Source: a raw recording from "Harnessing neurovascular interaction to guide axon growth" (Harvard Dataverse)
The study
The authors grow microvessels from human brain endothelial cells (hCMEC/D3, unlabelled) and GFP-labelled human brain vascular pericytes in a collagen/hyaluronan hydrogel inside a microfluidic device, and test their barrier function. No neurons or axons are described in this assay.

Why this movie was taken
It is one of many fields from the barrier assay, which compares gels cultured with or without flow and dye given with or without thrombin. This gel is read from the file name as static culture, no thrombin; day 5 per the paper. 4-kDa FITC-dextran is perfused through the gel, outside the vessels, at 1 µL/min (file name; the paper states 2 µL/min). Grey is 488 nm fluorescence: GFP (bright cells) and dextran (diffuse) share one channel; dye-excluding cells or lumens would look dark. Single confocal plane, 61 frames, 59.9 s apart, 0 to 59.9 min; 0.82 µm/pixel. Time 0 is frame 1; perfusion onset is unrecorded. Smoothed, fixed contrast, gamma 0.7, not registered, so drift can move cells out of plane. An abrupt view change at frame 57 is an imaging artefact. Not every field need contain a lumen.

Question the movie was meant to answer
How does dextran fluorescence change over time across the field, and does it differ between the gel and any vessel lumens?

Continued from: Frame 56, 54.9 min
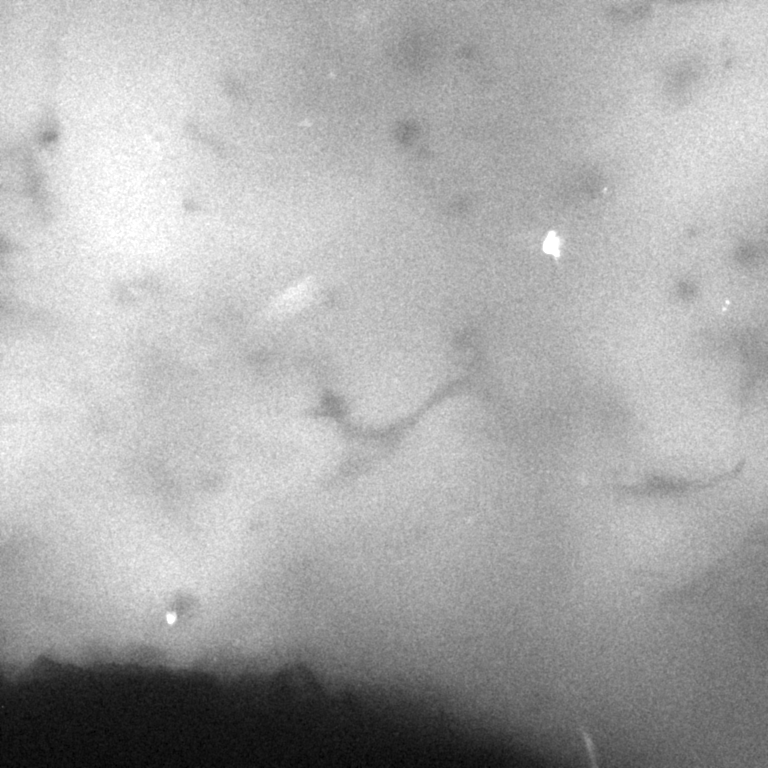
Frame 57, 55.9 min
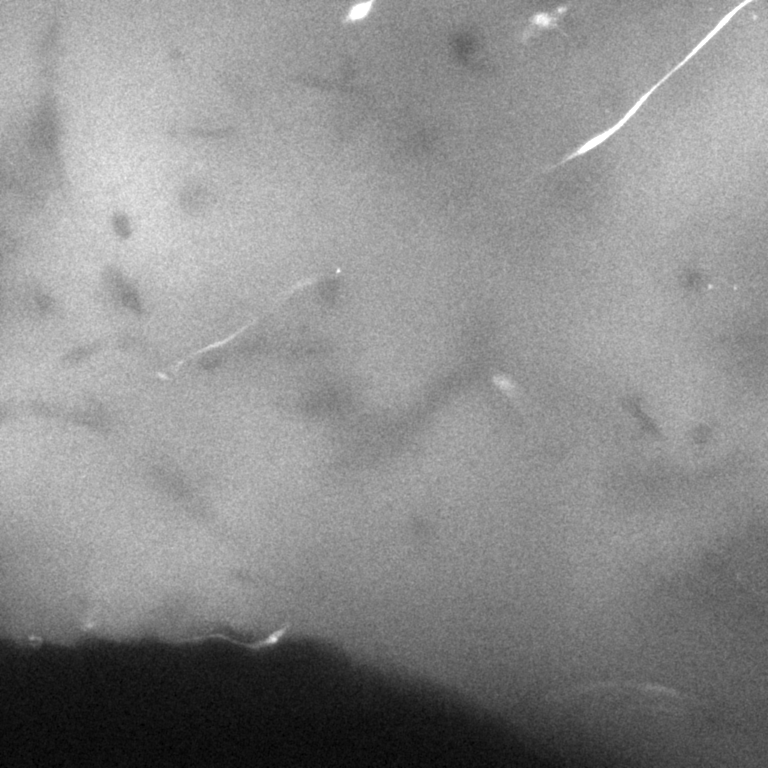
The gel has not remodelled in this minute. An abrupt focus jump now shows another depth of the same culture, so neither the missing pericytes nor the 20–30% dimmer matrix means cell loss or dextran washout. The curved strand remains in place as a blurred shadow.

At this depth, pericytes are long and slender: one extends well over 200 µm through the far gel. The hazes seen at the start now resolve, place for place, into these cells, including the long pericyte and the thin, wavy process beside the strand. That confirms they were cells out of plane and that their bodies have not moved appreciably in an hour. The wavy process's tip lies next to a dye-excluding body, where contact is possible but unproven.

The broad dark region continues through depth, but its border lies about 15–25 µm further into the gel here, so its face slopes or bulges. A thin GFP cell follows that border, probably a pericyte spread on it, and an initial haze marked the same spot. Pericytes can line a vessel wall this way, but they also spread on gel edges and device walls. With no endothelial layer resolved, the region's identity and junctional tightness remain open.

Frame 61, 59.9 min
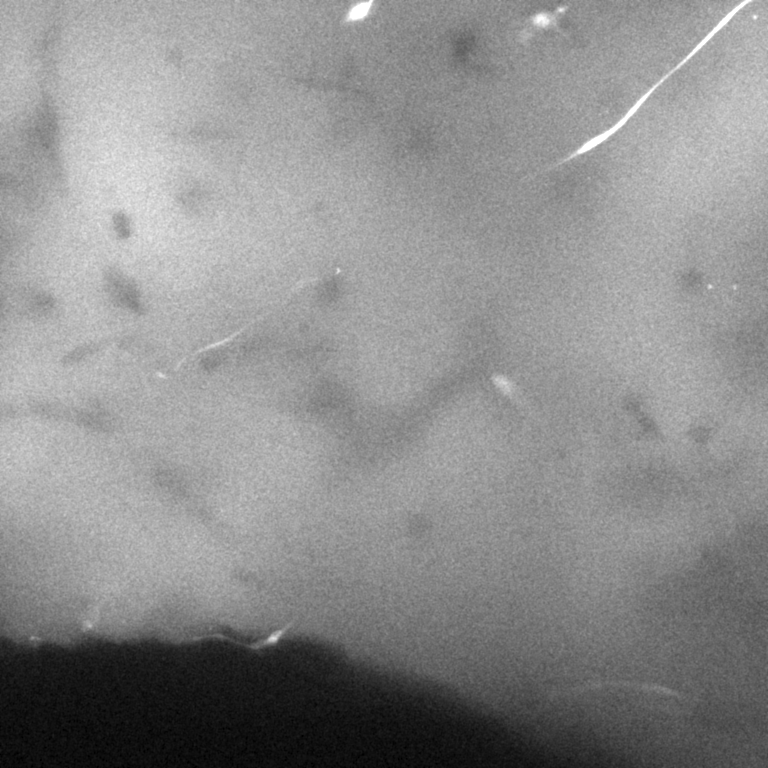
The culture is essentially unchanged at this new depth. The matrix holds its dextran load over four minutes, with the same light and shaded patches, so tracer supply and clearance probably balance here too.

The long pericyte in the far gel keeps its course and thickness, showing no measurable migration or contraction. The wavy pericyte process beside the strand fades while both ends stay put, and the small GFP body near the strand's far end shows a slightly longer tail. These opposite changes fit slow focus drift better than retraction or growth. Unlabelled cells still exclude dye, and the strand remains a blurred shadow.

The broad region ends the hour nearly black, with the thin GFP cell still on its border. Overall, the gel gained about 60–70% of its final dextran signal in the first 11 min and levelled off only near 45 min. Without a resolved endothelial wall, the region's darkness cannot be credited to tight junctions. A closed hCMEC/D3 lumen a few hundred micrometres wide would probably have gained visible dye in an hour, since even 10-kDa dextran crosses this cell line at about 15 × 10⁻⁶ cm/s in one chip (PMC6584314). A device wall or gel boundary is therefore likelier than a sealed lumen.

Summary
Human brain endothelial cells and GFP-labelled pericytes share a collagen/hyaluronan gel, and dextran entering around them tests which structures exclude it. At 0 min the signal is mostly pericyte GFP, with perhaps a trace of dye upstream. Dextran rises sharply between 2 and 3 min and crosses the field by 5 min, probably helped by interstitial flow. Loading then slows but continues: by 11 min the gel holds about 60–70% of its final signal, and it levels off only at about 43–46 min. The far gel lags early and gains proportionally more; from about 26 min all parts rise together.

As the dye arrives, the upper gel and its cells shift about 8 µm, then largely return by 18–26 min. Unlabelled cells, probably endothelial, stay dark, including a curved strand roughly 150 µm long. A broad region along one edge remains nearly black. Most gradual cell changes fit focus drift. After the focus jump at 55.9 min, the initial hazes resolve into long pericytes at another depth, one lying along the dark region's border, with little change by 59.9 min.

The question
Partly answered. Gel fluorescence rises steeply from about 2 to 5 min, then at a falling rate until about 45 min, and stays flat to 54.9 min. A second field bearing the same device label follows the same time course. Upstream gel leads, and stable patches persist that may be optical. Fluorescence after 55.9 min cannot extend this curve because the depth differs.

The gel-versus-lumen comparison is not answered. The broad region's interior stays at about 4–5% of the neighbouring gel's signal from 5 to 54.9 min, and the fall-off inside it hardly changes, as scattered light would give and inward diffusion would not. Since hCMEC/D3 barriers are only moderately tight (PMC7449095), a device wall or gel boundary is likelier than a sealed lumen, but no wall is resolved. The dark cells and strand show exclusion without a resolved lumen, so junctional tightness cannot be inferred.

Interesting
1. The gel recoils. Distant specks and the branched pericyte sit about 8 µm from their starting positions at 3–4 min, about 5 µm at 5 min, and within 1–2 µm by 18 min, while the rounded pericyte moves less than 2 µm at arrival. Dye loading slows sharply just as the gel springs back, so a brief surge of flow may have driven both. Cells may therefore feel force as well as dye. Shared movement is well supported, and the second field shows it too; its cause is moderately supported. Track embedded beads while logging pressure.

2. A GFP cell, probably a pericyte, follows the dark region's border (59.9 min), where a haze already lay at 0 min. It could be lining a vessel or spreading on a gel edge or wall. Its position is clear, its meaning uncertain. Take a z-stack with brightfield, and stain CD31, ZO-1 and collagen IV.

3. The curved strand has a side branch and seems to meet a dark body at its arm's end (from about 11 min to 54.9 min). It could be an endothelial cord before lumen formation, or one long cell. Confidence is low to moderate. Label endothelial membranes and nuclei, image in 3D, and perfuse a second dye from inside any lumen.

